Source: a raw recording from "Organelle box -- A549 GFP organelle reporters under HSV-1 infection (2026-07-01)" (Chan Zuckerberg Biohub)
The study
Live A549 human lung adenocarcinoma cells, each well carrying one GFP-tagged organelle marker, are left uninfected or infected with mCherry-tagged herpes simplex virus 1 (HSV-1) at MOI 3 and filmed on a spinning-disk confocal.

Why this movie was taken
It is one of 16 infected fields (well B2) for the marker H2BC21; 9 uninfected fields (well A2) are the control. The collection records organelle markers with and without infection; this field was not chosen for what it shows. Top left: GFP-H2BC21 (chromatin), a maximum projection that may not span the cells' whole depth. Top right: label-free phase reconstructed from brightfield, one plane. Bottom left: viral mCherry, which fills infected cells, one plane. Bottom right: Hoechst (DNA), one plane. Seven frames, every 3 h from 0 to 18 h after virus was added; 0.351 µm per pixel. Fluorescence is reduced in size, with gamma 0.7 and fixed contrast; the brightest parts can saturate. Bleaching, drift and focus are uncorrected. Cells can move, divide or detach unseen between frames, and fields of one well may overlap.

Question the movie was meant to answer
None is stated for this field; one to ask is whether chromatin marker, DNA stain, cell shape or viral mCherry signal change over 18 h after virus is added, and if so when and in which cells.

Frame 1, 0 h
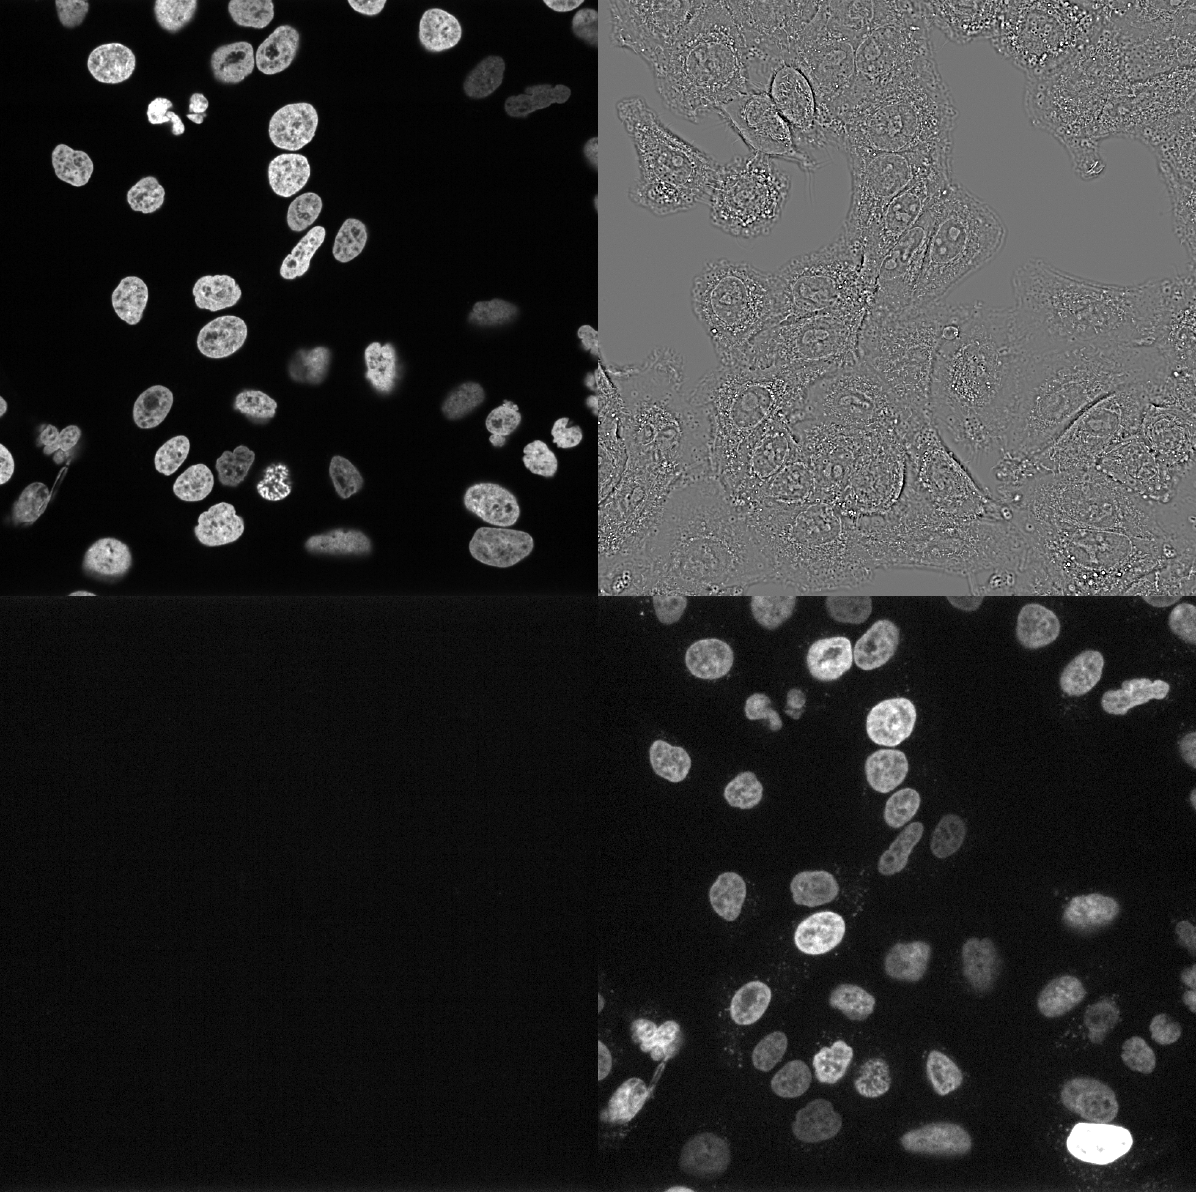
These A549 cells are epithelial-like lung cancer cells whose nuclei are the workplace HSV-1 needs. GFP-H2BC21, a core histone, packs into nucleosomes and so shows host chromatin, while Hoechst binds DNA. In other work, HSV-1 capsids travel to nuclear pores and release their genome, and viral genes are then expressed in waves. Small viral replication compartments appear in the nucleus, merge, and push host chromatin toward its edge (PMC6832731). The experiment can test whether that remodelling appears here, and whether it tracks with viral mCherry and changes in cell shape.

At 0 h the cells show no detectable viral expression: mCherry is at background, as expected before viral genes have been read, though this cannot tell us whether particles have bound or entered. Most cells are flat and spread in connected patches, and their interphase chromatin is finely textured around dark, histone-poor gaps, many of them probably nucleoli. One nucleus has condensed into discrete clumps, probably in prophase. The population is already irregular: some nuclei are lobed, and one pair seems joined by a thin chromatin strand, probably a bridge left by faulty segregation. Two adjoining, still incompletely flattened cells hold compact, bright, unequal chromatin masses, so they are probably daughters finishing a faulty division. Because these abnormalities precede viral expression, they should not later be credited to infection.

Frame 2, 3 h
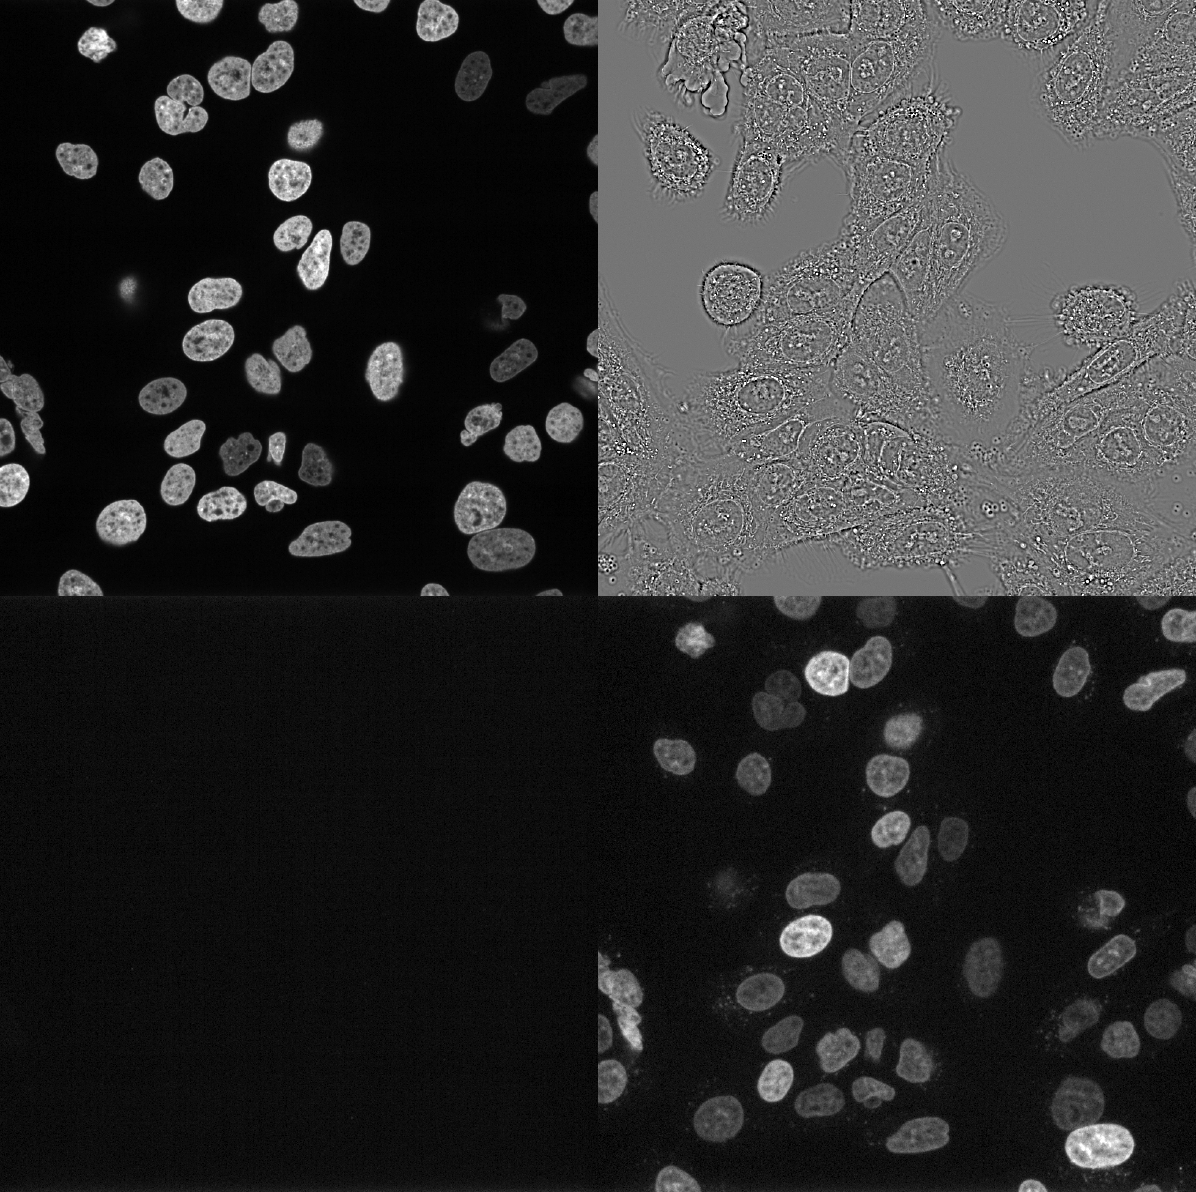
Viral expression is only just detectable at 3 h, in a single cell cut by the edge of the field, where mCherry rises slightly above background. Every other cell remains at background, although infection may already have begun in them, since a fluorescent protein must be made and mature before it shows. Host chromatin remains spread through most nuclei, with no clear margination; sharper texture in some may be focus.

Meanwhile the cell cycle continues. The prophase nucleus has been replaced by two small nuclei, one with a round bud, so that cell has probably divided and re-formed interphase chromatin imperfectly. The compact, bright chromatin of the two unfinished daughters has given way to paler, lobed interphase nuclei, as expected when mitotic chromosomes decondense after faulty segregation.

A few cells change shape. One isolated, spread cell has rounded, leaving its nucleus small and blurred, probably lifted out of focus. Another has retracted into a ruffled, blebbed outline around a compact, clumpy nucleus. Early viral effects, stress, or mitotic entry in the rounded cell are all possible; without mCherry in either cell, neither change can be assigned to HSV-1.

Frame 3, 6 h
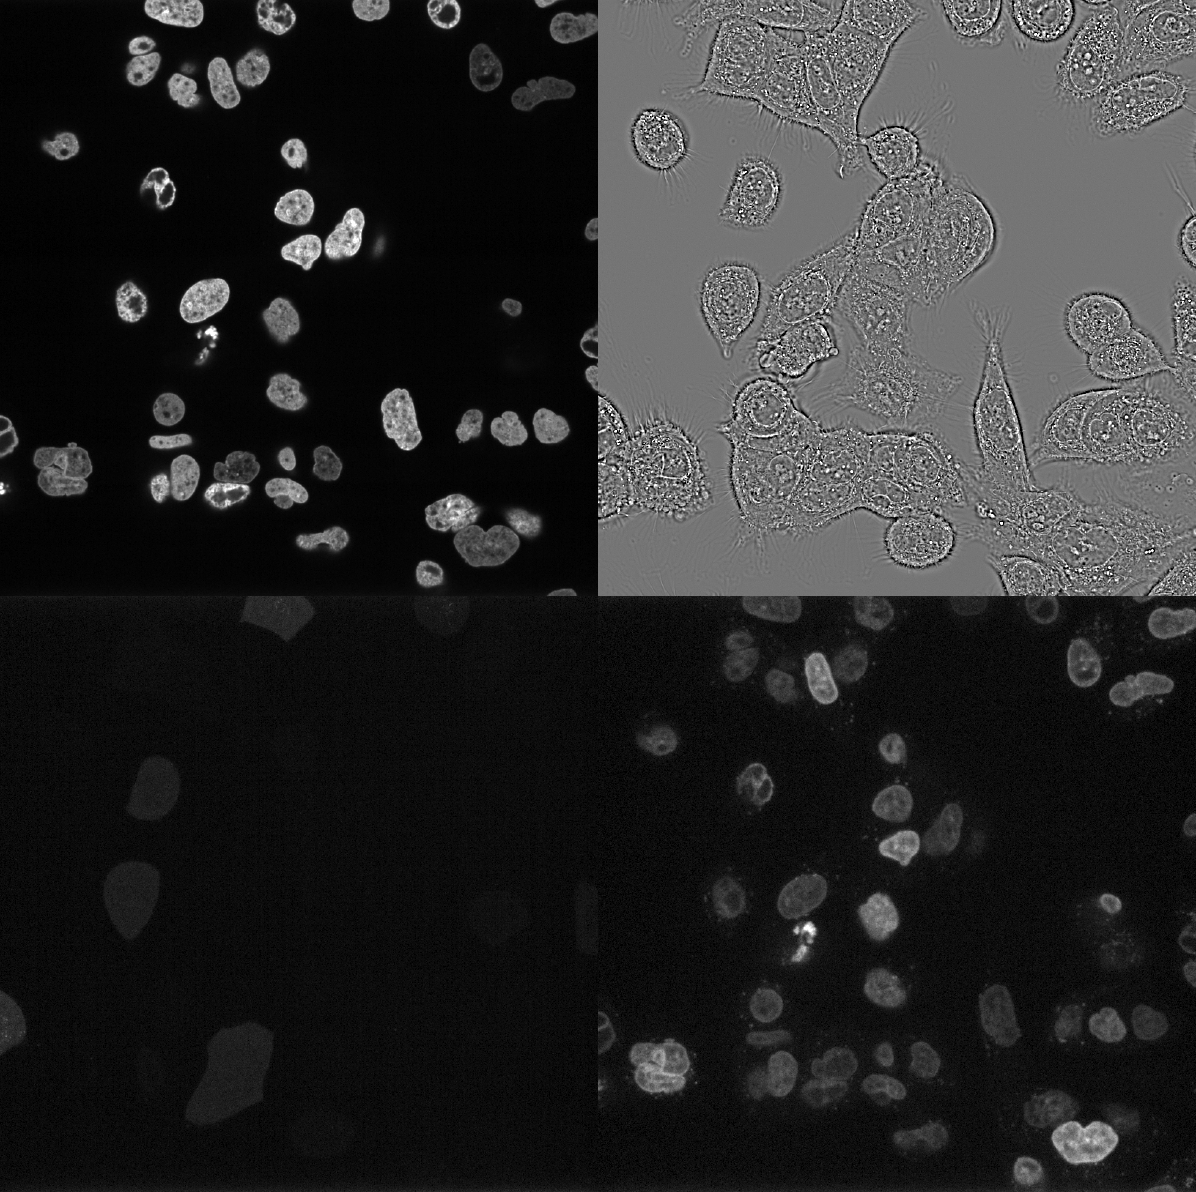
HSV-1 gene expression is now plain, and host chromatin is reorganising in the same cells. mCherry stands above background over about a quarter of nuclei, at different levels, so infection is not progressing in step; the brighter cells at the field's edges already contain mCherry puncta. In several positive cells, H2BC21 has been pushed into a peripheral shell, strands or coarse clumps around large histone-poor spaces, and Hoechst shows similar rims. This fits expanding viral replication compartments, though no viral DNA or protein marker confirms them. Most mCherry-negative nuclei keep their fine texture, but a few have an enlarged dark centre, perhaps an earlier stage.

The cell that rounded at 3 h is probably the one now teardrop-shaped and mCherry-positive with clumped chromatin, so early infection becomes likelier there than mitosis.

Cell shape changes more widely: patches contract and gaps open, so cells cover roughly 60% of the field instead of about 75%, and rounded cells trail thin retraction fibres. Many lack visible mCherry, but uninfected cells spread further over the same hours, which favours an early or undetected effect of infection. One compact, mCherry-negative cell holds condensed chromatin in separate clumps and bulges at both ends, probably a faulty mitosis, though dying could look similar.

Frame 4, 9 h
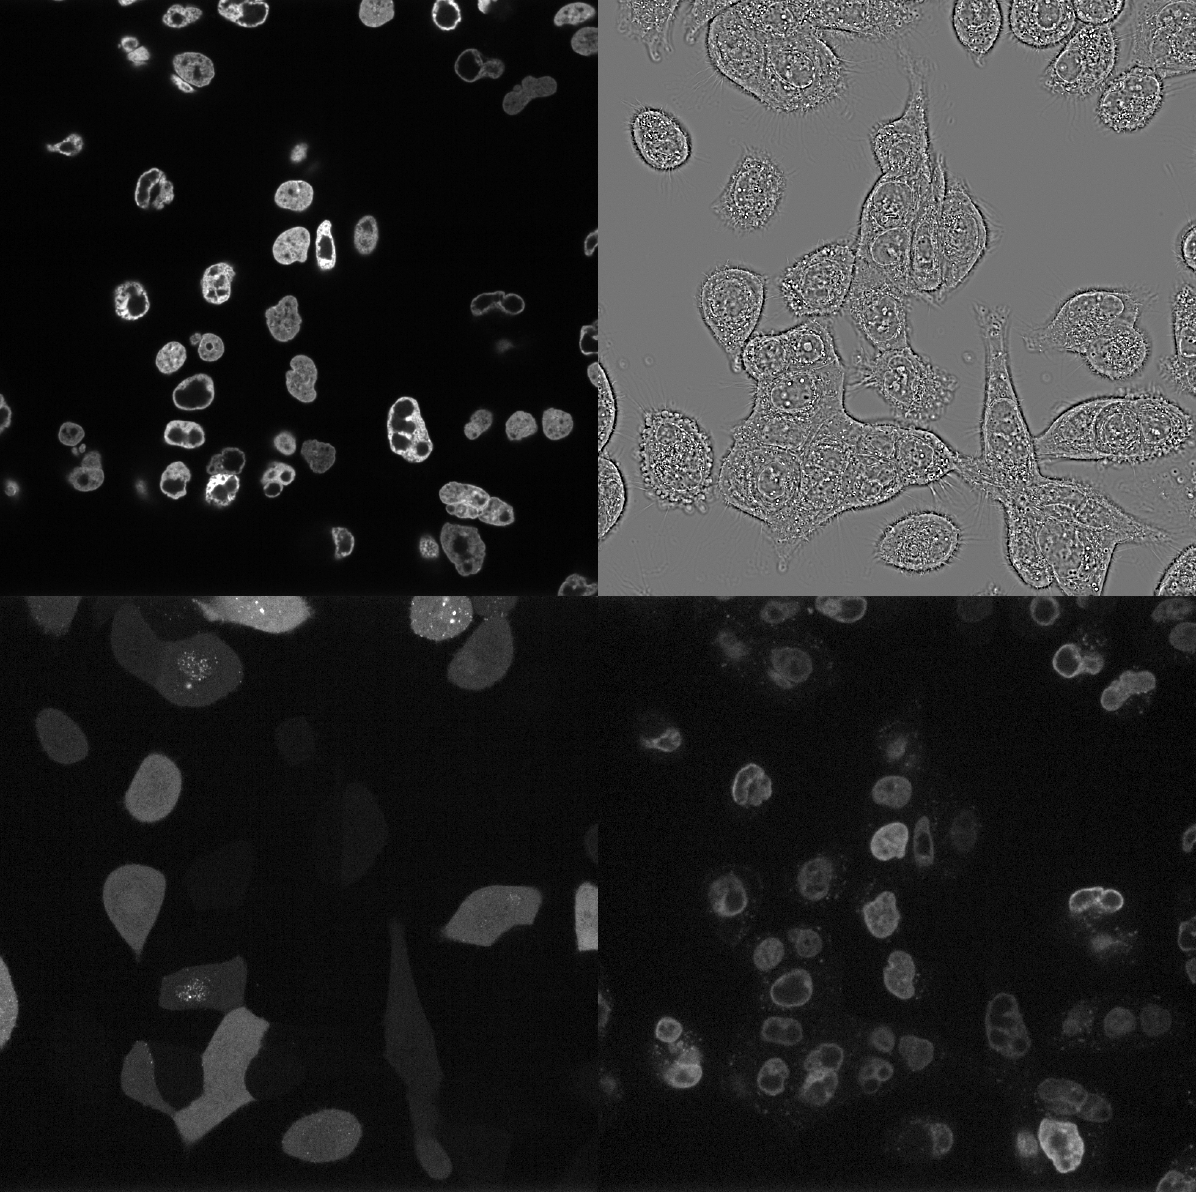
Infection is spreading through its expression stage: viral mCherry has brightened in cells already positive at 6 h and now stands above background over about 60% of nuclei, still at very uneven levels. Host chromatin is reorganising alongside it. The teardrop cell's scattered chromatin gaps have become one large histone-poor space, and a big elongated nucleus that was finely textured at 6 h now has several round voids, although its cell is only faintly mCherry-positive. Other hollowed nuclei lie in cells with little or no mCherry, so this remodelling can become visible before strong reporter signal. Hoechst also outlines many rims, so host DNA is probably displaced with its histones by growing replication compartments.

Several nuclei without mCherry keep their normal texture. At least four positive cells now have clear mCherry puncta, in two of them clustered over or near the nucleus; their nature is unknown.

The condensed, clumped chromatin seen at 6 h has given way to two small round interphase nuclei, one with a bud, as a faulty mitosis would leave. No other cell is visibly dividing. Contraction is not uniform: infected cells range from spread to rounded.

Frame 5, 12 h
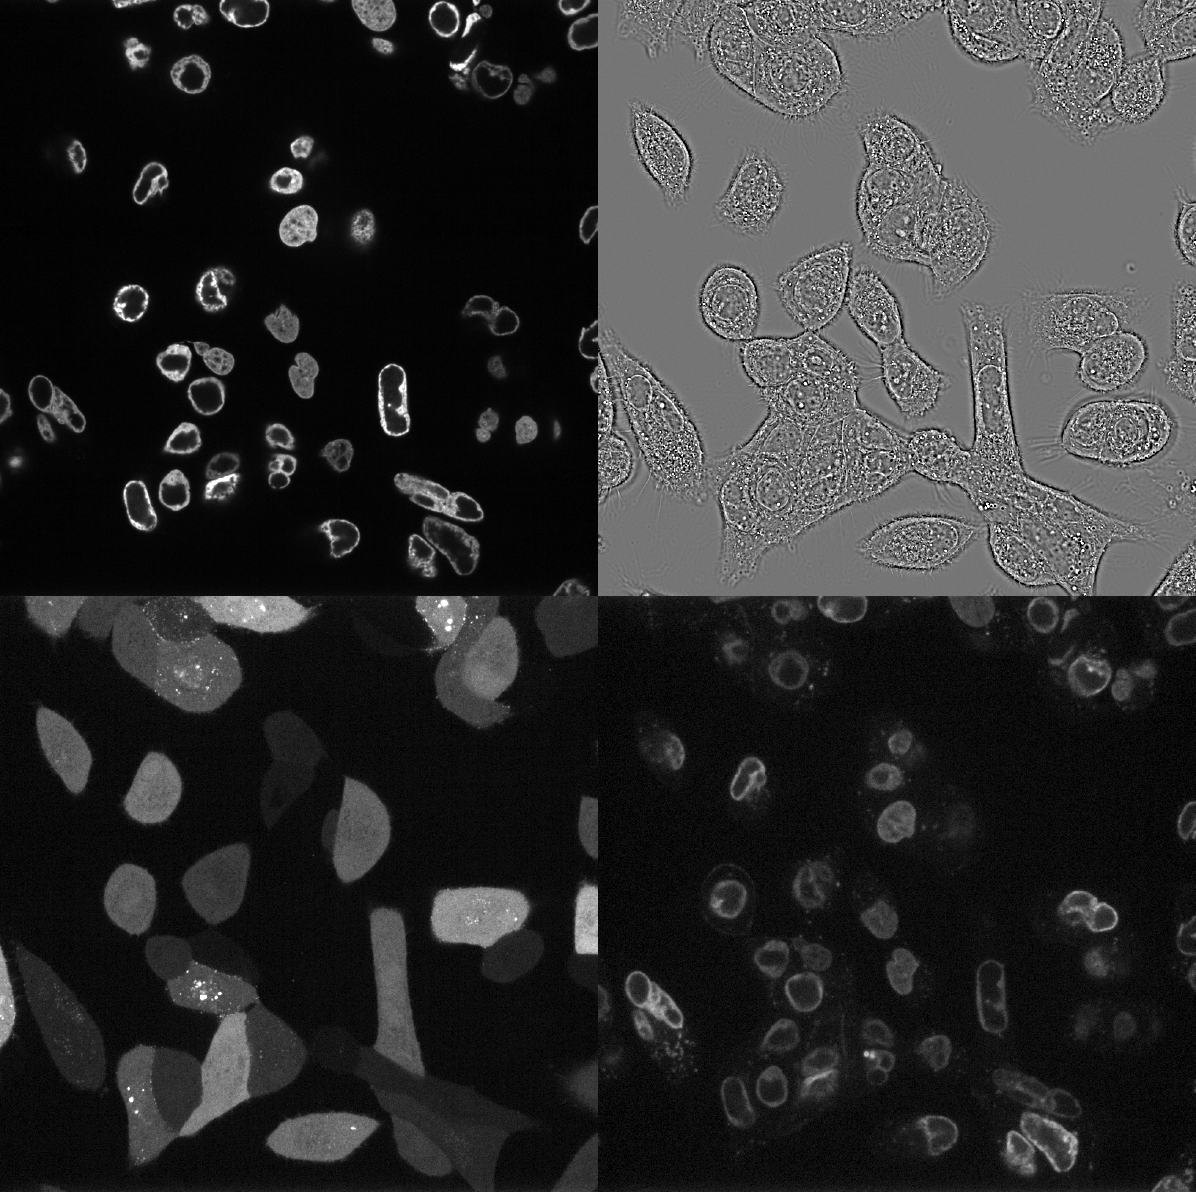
HSV-1 expression now reaches most cells, and host chromatin remodelling is moving from several gaps to one. The column-shaped cell, faint at 9 h, is clearly mCherry-positive, and the round voids in its elongated nucleus have merged into one histone-poor space with a thin H2BC21 shell and a few residual clumps. Hoechst follows the same rim, so neighbouring replication compartments have probably enlarged and coalesced, as seen with labelled compartments in other cells (PMC6832731), displacing host DNA with its histones.

A broad cell whose multiple nuclei were mostly finely textured at 9 h is probably the one now elongated, with hollowed nuclei but only faint mCherry, again placing chromatin change ahead of strong reporter signal. The link is loose, however: one cell brightened sharply while its small, blurred nucleus shows no clear shell. Two neighbouring mCherry-negative nuclei keep their texture.

mCherry puncta have become larger and brighter, and some now sit in rows along cell–cell borders in the upper and central patches, suggesting accumulation in vesicles, aggregates or virus at junctions. Near the upper edge, one nucleus has become a dense, bright sheet of chromatin in a cell that is still spread. The teardrop cell has withdrawn its tail, and the central patch has contracted and split, consistent with weakening adhesion.

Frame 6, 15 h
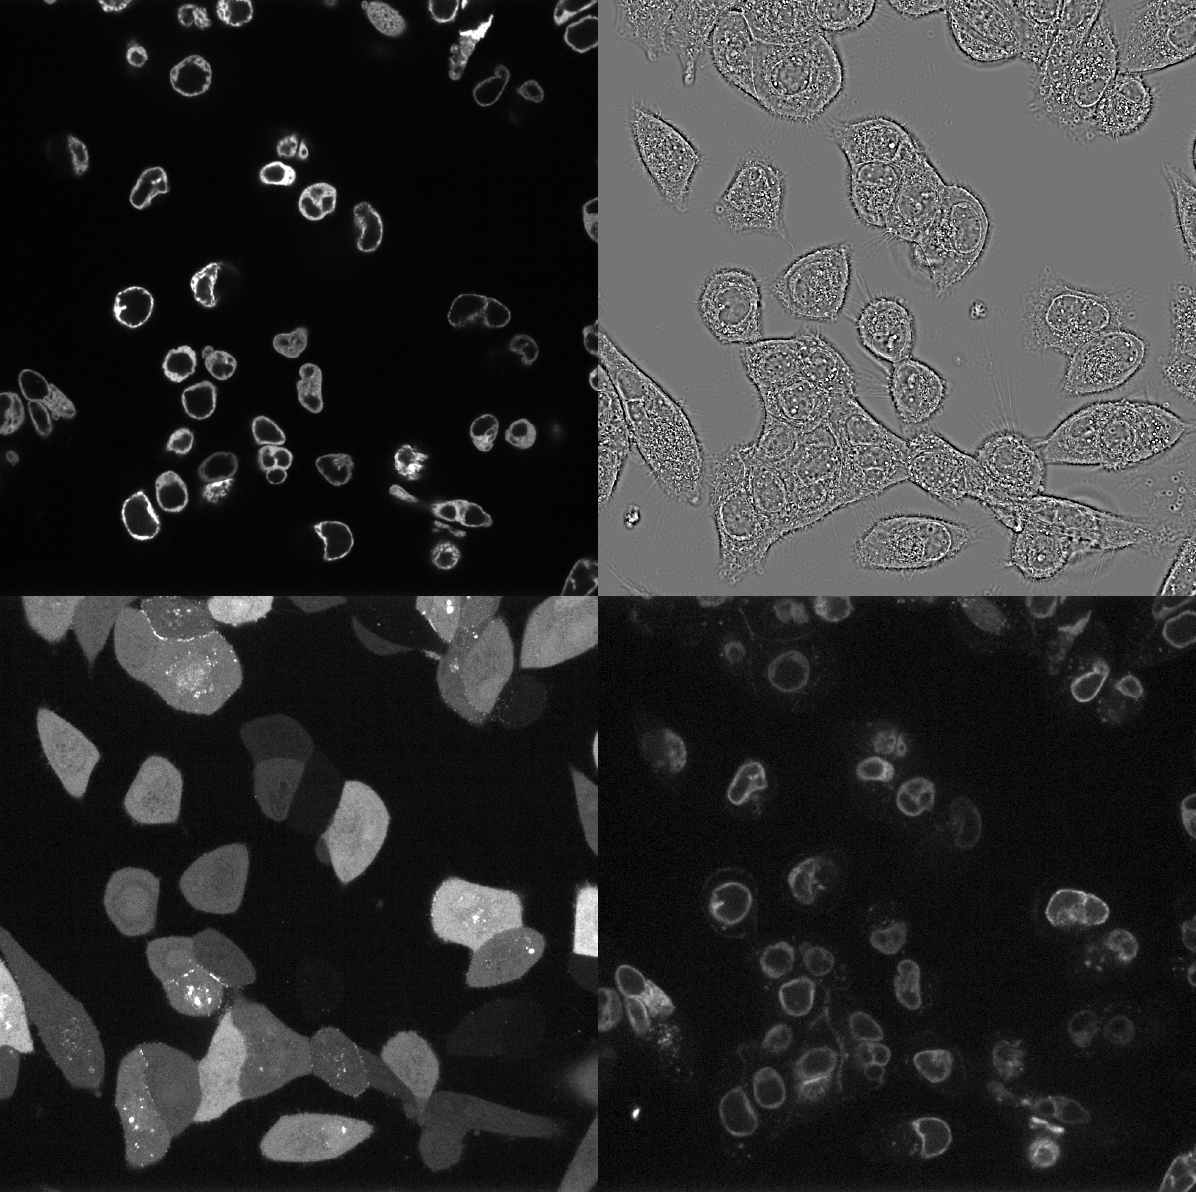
Viral remodelling is now reaching the late cells, while some advanced ones lose their shape. The nucleus at the centre of the upper patch, finely textured at 12 h, has hollowed into a shell crossed by chromatin strands, though its cell is barely mCherry-positive; two nuclei in a nearly mCherry-negative cell on the right also show new gaps. The two near-negative neighbours have followed: large voids have opened in one nucleus and smaller ones in the other, with mCherry scarcely above background. The bright cell I called an exception now has a clear, histone-poor nucleus, so its earlier blur was probably focus.

The column-shaped cell has collapsed into a round one, its area roughly halved, leaving retraction fibres, and its smooth chromatin shell has crumpled into dense clumps. Lost adhesion and cytoskeletal tension could let the nucleus buckle; early death is possible. Rounding is not required, though: a brightly positive cell in the lower patch has narrowed but stays attached, and its chromatin has also shrunk into clumps. The two near-negative neighbours have rounded with only mild nuclear change, so shape change does not require strong reporter signal.

The mCherry puncta lining cell–cell borders have brightened. HSV-1 is known to send virions to junctions for direct spread (PMC8704881), but these spots could also be vesicles or aggregates.

